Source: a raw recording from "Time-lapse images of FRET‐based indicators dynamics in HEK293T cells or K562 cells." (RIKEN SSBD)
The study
Clustered protocadherins are cell-surface adhesion proteins involved in neuronal self-recognition. FRET-based indicators of their binding between cells are tested in acceptor-photobleaching movies, comparing original with optimized linkers and matched with mismatched protocadherin pairs.

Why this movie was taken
It is one of several recordings of the matched γB2 pair with original (pre-optimization) linkers. Two separately transfected populations of live human HEK293T cells were mixed and imaged 24 h later: one expresses mouse γB2 with the donor mTurquoise2 in EC1, the other γB2 with the acceptor Venus in EC5; both lack the intracellular domain. Both panels show the same 27.6 x 7.2 µm field at a donor-acceptor cell contact: top, cyan, donor (405 nm excitation); bottom, yellow, Venus excited directly at 515 nm (not a FRET channel). Single confocal plane, 60x, 60 frames about 1.04 s apart, 0 to 61.3 s. Between frames 10 (9.3 s) and 11 (10.4 s), a full-power 515 nm pulse was aimed at an undrawn 2.8 µm circle, about 60% from the left and 38% from the top of each panel. Donor brightening there would indicate FRET. Lightly smoothed, enlarged 3x, fixed contrast per channel, no drift or fading correction; the brightest donor pixels saturate.

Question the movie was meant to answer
When Venus is targeted for bleaching at the contact, does donor brightness in that spot change, and how do both signals behave over the minute?

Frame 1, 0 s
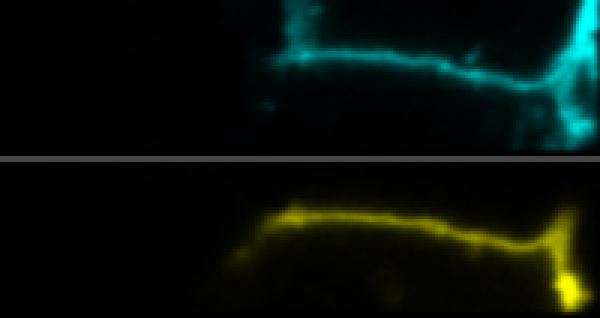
Two HEK293T cells press together here, and γB2 protocadherin from each lines their shared border. The donor cell carries mTurquoise2 in EC1, and its neighbour carries Venus in EC5. In the γB2 crystal structure, matched molecules bind antiparallel through EC1-EC4 (PMC5106212), so EC1 of one lies near EC4, and thus near EC5, of its partner. Matched binding could therefore bring donor and acceptor within FRET range, a few nanometres. With the intracellular domain removed, the movie tests extracellular adhesion rather than downstream signalling.

The contact is already established: donor and Venus trace the same thin, continuous seam. At its far end from the bright junction they part, which places the two cells on opposite sides. Venus is stronger along the seam than on its free edge, as if trans binding traps it there. mTurquoise2 shows no such contrast: its free membrane, broad and so probably tilted, carries as much signal as the seam. Tilt therefore limits both readings.

At the other end the donor wall is at least twice as strong and lacks Venus, so it may be folded membrane or two donor cells meeting at a three-way junction. A short donor-only spur beside the seam is a small protrusion or an elongated vesicle.

Overlap at optical resolution does not prove binding. The coming pulse, aimed at mid-seam, asks whether destroying Venus releases mTurquoise2 from quenching.

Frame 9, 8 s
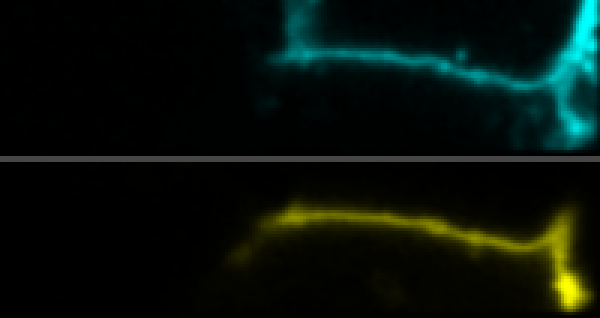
Before the pulse, the adhesive contact is essentially at rest. mTurquoise2-γB2 and Venus-γB2 keep the same course along the seam, with no clear change in the brightness of either. That gives the FRET test a steady baseline, although steady pools could still hide molecules exchanging within the membrane.

The moving parts are donor-only. The small spur beside the seam contracts into a round spot and shifts about half a micrometre along the contact. It lies on the donor cell's side, so an endosome or carrier now looks likelier than a protrusion. Another donor spot appears in the dark pocket beside the bright junction at 4 s, then lies about 1 µm away at 5 s and near the thick membrane by 7-8 s. If this is one vesicle, its speed of about 1 µm/s fits microtubule motor transport, though entry into the focal plane could explain its sudden appearance. The pocket lies across the thick membrane from the main donor cell's interior, so this spot may belong to a fold of that cell or to a second donor cell. Neither spot has a visible Venus partner, so these are probably γB2 trafficking inside donor-expressing cells, rather than bound complexes pulled from the contact.

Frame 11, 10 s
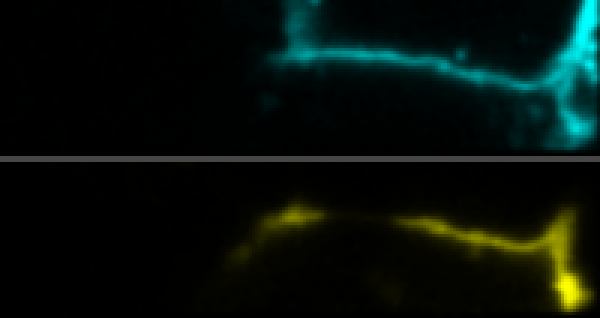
The pulse has destroyed about 90% of the Venus fluorescence over a stretch of the contact about 3 µm long, with partial loss tapering beyond. mTurquoise2 now shines about 20% brighter along that same stretch, most where most Venus was lost, and shows no comparable rise farther along the seam. This is the change expected if matched γB2 had held donor and acceptor within FRET range: without a working Venus to take its energy, mTurquoise2 emits more itself. Averaged over bound and unbound donors, it would mean an apparent FRET efficiency near 17%. It supports trans binding here, although a Venus photoproduct could mimic it. So could yellow-light activation of the donor, which raised CFP by 10-15% without any acceptor and also affected Cerulean (PMC3072413). The rise also still has to persist.

The contact itself remains intact. The donor membrane runs unbroken across the Venus gap and keeps its course, so the pulse has darkened a fluorophore rather than visibly pulled the cells apart, and the γB2 pairs probably stay bound.

Venus on both flanks is still bright, with fairly distinct borders to the gap. Little unbleached protein has therefore entered within about a second, too soon to tell slow diffusion from molecules held by adhesion.

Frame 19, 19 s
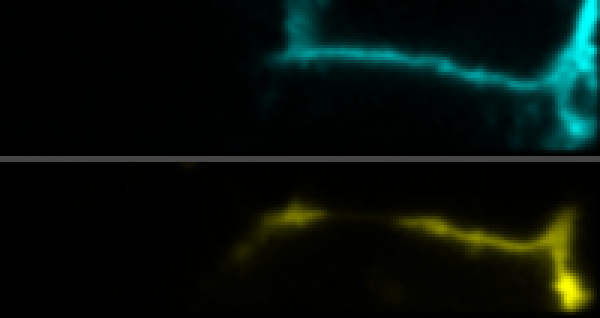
The bleached stretch of the contact stays dark, so neighbouring Venus-γB2 is barely moving into it. Nine seconds after the pulse the gap is as wide as before, its borders have not softened, and Venus inside has crept only from about 10% to 13% of its starting level. LI-cadherin in HEK293 cells diffuses at 0.42 µm²/s when free and still at 0.12 µm²/s in contacts (PMC3478510); at 0.1 µm²/s the gap should already be more than a quarter refilled. The slow refill therefore suits γB2 held in place by trans partners, and probably by cis neighbours in the same membrane, though crowding or bleaching above and below the focal plane would also delay it.

mTurquoise2 along that stretch settles slightly, from about 20% to 16-17% above its starting level, but keeps most of its gain. That is what lasting loss of the acceptor predicts, and it argues against a brief flash artefact, but not against a stable Venus photoproduct or an activated donor.

The donor cell's vesicle holds its place until 15 s, then dims while shifting away from the seam at 16 s and is gone by 18 s. It probably left the focal plane; its retreat argues against fusion with the contact.

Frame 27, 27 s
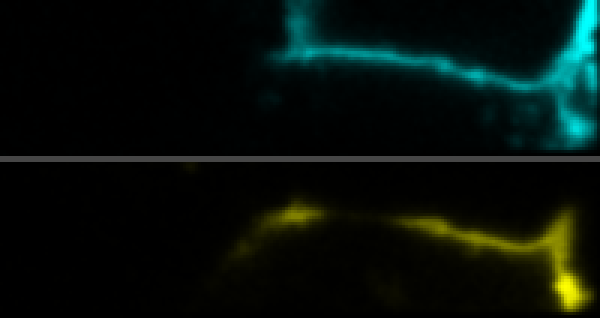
The contact still holds its Venus-γB2 largely in place. About 17 s after the pulse the bleached stretch remains dark and its borders have not measurably advanced. At 0.1 µm²/s, molecules would spread nearly 2 µm in that time, enough to refill more than a third of the gap, so effective mobility here is probably tenfold lower or less. This strengthens the case for γB2 anchored by trans and cis binding, though crowding remains possible. mTurquoise2 stays continuous across the gap and keeps a gain of about 16% relative to the rest of the seam, as expected if bound pairs keep their dead acceptors.

The contact is not quite still: its free end has crept about 0.1 µm toward the donor cell in both channels, so the two membranes move together.

The bright junction is livelier: from about 22 s the donor membrane around the dark pocket rearranges, and its outer wall resolves into a separate strand. Venus there keeps its shape, so this is probably a fold or ruffle, of this donor cell or a second one, not engaged with the Venus cell.

Faint donor-channel spots persist on the Venus cell's side of the seam. Lacking visible Venus, they could be internalised donor γB2, out-of-plane donor membrane or autofluorescent lysosomes.

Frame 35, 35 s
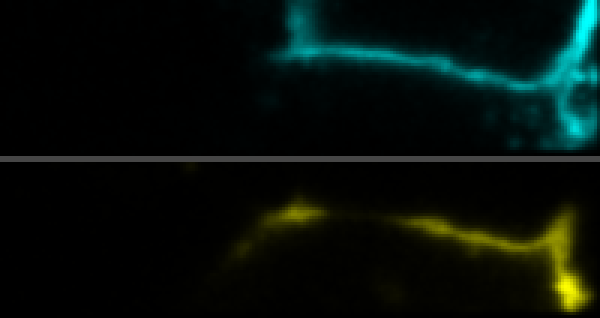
Donor-positive membrane at the bright junction remodels where the Venus cell does not hold it, while the adhesive seam changes only slowly. Until about 32 s the dark pocket there is tall and narrow. At 33 s a bright knob of mTurquoise2-γB2 pushes into its upper part from the thick membrane, and by 34-35 s this has become a strand crossing it, leaving a rounder pocket about 1 µm wide below. The pocket's inner wall, which Venus also lines, barely moves. This contrast suggests that trans adhesion steadies the inner wall while unengaged donor folds ruffle, probably driven by actin. A single plane cannot show whether the strand fused across or a fold moved into focus.

About 25 s after the pulse the bleached stretch is still dark, with no measurable advance at its borders, and mTurquoise2 there shows no clear decline, so γB2 still looks largely immobile. The contact's free end, however, has now crept about 0.15 µm toward the donor cell, donor and Venus together.

Two diffuse donor-only patches appear beside the seam at 33 s; one sharpens to a spot at 34 s and both are gone by 35 s. These are probably vesicles crossing the focal plane inside the donor cell.

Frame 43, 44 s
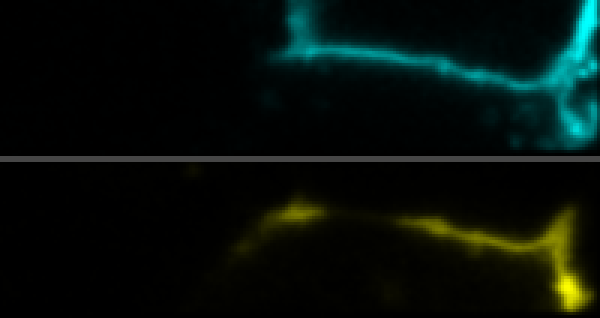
The donor-positive membrane at the junction keeps remodelling while the adhesive contact stays joined. The mTurquoise2-γB2 strand that crossed the dark pocket shifts toward the thick donor membrane by about 38 s. By 39-41 s it is only a short stub there, and the pocket is taller again. The stub brightens at 43 s, then appears as a beaded strand slanting outward at 44 s. This reversal makes a lasting fusion across the pocket unlikely, favouring the mobile fold or ruffle suggested earlier, probably actin-driven. Venus follows none of it, and the shared inner wall barely moves. The seam's free end continues its slow creep, now about 0.17 µm toward the donor cell, with both proteins moving together.

Some 33 s after the pulse, the bleached stretch of Venus-γB2 is still dark, with borders where they were. Diffusion at 0.1 µm²/s would spread molecules about 2.6 µm by now, so anchored γB2 remains the better reading. Unbleached Venus has itself faded by roughly 12% since the start, mostly from the pulse's fringe and repeated imaging, but allowing for this reveals no further recovery. mTurquoise2 stays continuous there without a clear relative loss, consistent with lasting donor dequenching.

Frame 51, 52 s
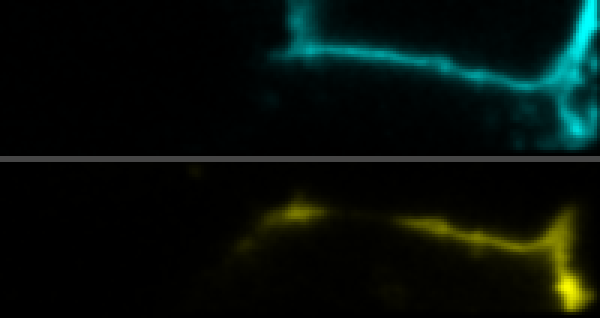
The donor-positive fold at the junction withdraws within about a second, while the adhesive contact stays joined. The beaded mTurquoise2-γB2 strand seen at 44 s no longer spans the pocket at 45 s, leaving a bright knob on the thick donor membrane that lingers to 51 s and is weaker by 52 s. A retracting fold or ruffle, probably actin-driven, or one slipping out of focus would explain this. Venus on the shared inner wall barely changes, so the Venus cell still does not appear to hold that fold.

Some 42 s after the pulse, only a faint trace of Venus-γB2 marks the bleached stretch, and its borders remain where they were. This continues to favour anchored γB2, with no clear recovery. mTurquoise2 there keeps a gain of about 15% relative to the rest of the seam, still compatible with lasting dequenching. The seam's free end has moved about 0.2 µm toward the donor cell since the start, and donor and Venus have moved equally, so the membranes have stayed attached.

The faint donor-channel spots on the Venus cell's side keep nearly the same positions, so they are not being rapidly transported, but their identity remains open.

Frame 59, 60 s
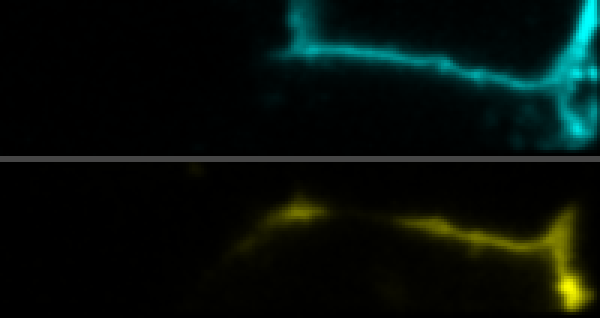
The adhesive contact ends the minute much as the pulse left it, with Venus-γB2 still failing to refill the bleached stretch. About 50 s after the pulse the gap keeps its original width, with only about a tenth of the Venus inside. Diffusion at 0.1 µm²/s would have refilled it to about half by now; the unchanged borders suggest an effective mobility below 0.01 µm²/s, so most γB2 here is probably held by trans and cis binding, although crowding could contribute. mTurquoise2 stays continuous there and keeps a gain of about 15% relative to the rest of the seam. A modest, lasting donor gain fits FRET between bound γB2 partners, but excluding a Venus photoproduct or light-activated donor needs mismatched-pair, Venus-only and donor-only controls.

The donor-positive membrane at the junction remains active. At 55-56 s an mTurquoise2-γB2 strand closes around a small round pocket about half a micrometre wide; at 57 s a bright knob juts from the thick membrane at that site, and by 60 s bright knobs face each other across the pocket. Their return near the earlier site suggests a recurring fold or ruffle, though vesicles in focus are possible. Venus shows no matching change.

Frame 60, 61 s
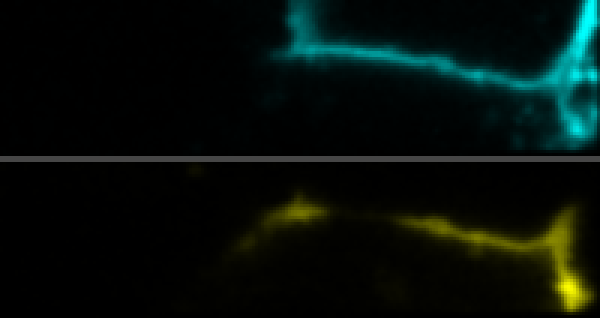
The adhesive contact does not visibly change in this last second. Venus-γB2 still leaves the bleached stretch nearly empty about 51 s after the pulse, and mTurquoise2-γB2 runs unbroken across it. The system therefore ends with most acceptor molecules apparently held in place, probably by trans and cis binding, and with about three quarters of the donor's initial gain remaining. That is the result expected if matched γB2 brings the two fluorophores within FRET range. This recording alone cannot exclude a Venus photoproduct or light-activated donor, or show how much the original linkers limit the signal.

Beyond the seam, the two mTurquoise2-γB2 knobs facing each other across the dark pocket keep their positions, with weaker signal between them. Their persistence slightly favours a membrane fold cut by the focal plane over two passing vesicles, but one second cannot settle it. Venus again shows no counterpart, so this membrane, whether of this donor cell or a second one, still appears unengaged by the Venus cell.

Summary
Two HEK293T cells adhere through γB2 protocadherin, one displaying mTurquoise2-EC1 and its neighbour Venus-EC5. The γB2 structure shows antiparallel EC1-EC4 binding (PMC5106212), which could bring these tags within FRET range. From 0 to 9.3 s both proteins lined the contact steadily, while donor-only spots, probably vesicles, moved nearby. By 10.4 s the pulse had removed about 90% of Venus fluorescence from about 3 µm of contact, and mTurquoise2 there had brightened by about 20%. The membranes stayed together. Venus-γB2 did not measurably refill the gap by 61 s, suggesting that adhesion holds most molecules in place, though crowding could contribute. The donor gain settled to about 15-17% and then held. Meanwhile donor-positive membrane bordering the dark pocket remodelled from about 22 s: a strand crossed it at 34-35 s, retreated by 39-41 s, returned slanting at 44 s, withdrew at 45 s and ringed a small pocket at 55-56 s. Paired knobs faced each other there at 60-61 s. Venus showed no counterpart, so this was probably an unengaged fold or ruffle, of this donor cell or a second one meeting at the junction.

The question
Partly answered. Between the last pre-pulse frame (9.3 s) and 10.4 s, Venus in the targeted stretch falls to about 10% while mTurquoise2 rises about 20% there, most where most Venus is lost and not farther along the contact. Venus inside stays at 10-13% to the end and the gap keeps its width. Unbleached Venus along the seam fades by about 18%, the donor hardly at all. After a small early loss, the donor gain lasts. This fits dequenching of bound γB2 partners, with an apparent FRET efficiency near 17%. Two other original-linker recordings rise similarly (18-19%), and three with optimized linkers rise more (29-50%), which suggests that much of the gain in those optimized recordings depends on donor-acceptor geometry; so few recordings, without matched expression, cannot rank the linkers firmly. A Venus photoproduct remains possible. So does yellow-light activation of the donor, which raised CFP by 10-15% without an acceptor (PMC3072413). Mismatched pairs, Venus-only and donor-only cells are needed.

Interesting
1. Venus-γB2 hardly exchanges along the contact for 51 s; borders that do not soften suggest an effective mobility below about 0.01 µm²/s. LI-cadherin trapped in HEK293 contacts still moves at 0.12 µm²/s (PMC3478510), so trans binding alone need not immobilise. γB4 lacking its intracellular domain forms ordered zigzag arrays at contacts, which the full-length protein does not (PMC11830823); a similar cis-trans array could hold γB2 here, and the deletion may even help. I am confident of the slow refill, moderately of the cause. Compare recovery on free membrane, with full-length γB2, with cis- or trans-binding mutants, and after calcium removal.

2. Donor-positive membrane repeatedly remodels at the pocket while the Venus-lined inner wall moves less than 0.05 µm. Adhesion may suppress local ruffling. Confidence is moderate for the contrast and low for the cause or the owner of the fold; fast volume imaging with an actin marker and Arp2/3 inhibition would test it.

3. The contact's free end, where the membranes part, creeps about 0.2 µm toward the donor cell between 0 and 61 s in both channels, while the rest of the seam toward the bright junction stays fixed. The pattern is a bend, not drift of the whole field, and it starts before the pulse. The bound membranes probably move together under cell tension. Confidence is high for the motion and low for the cause; inhibit myosin to test it.

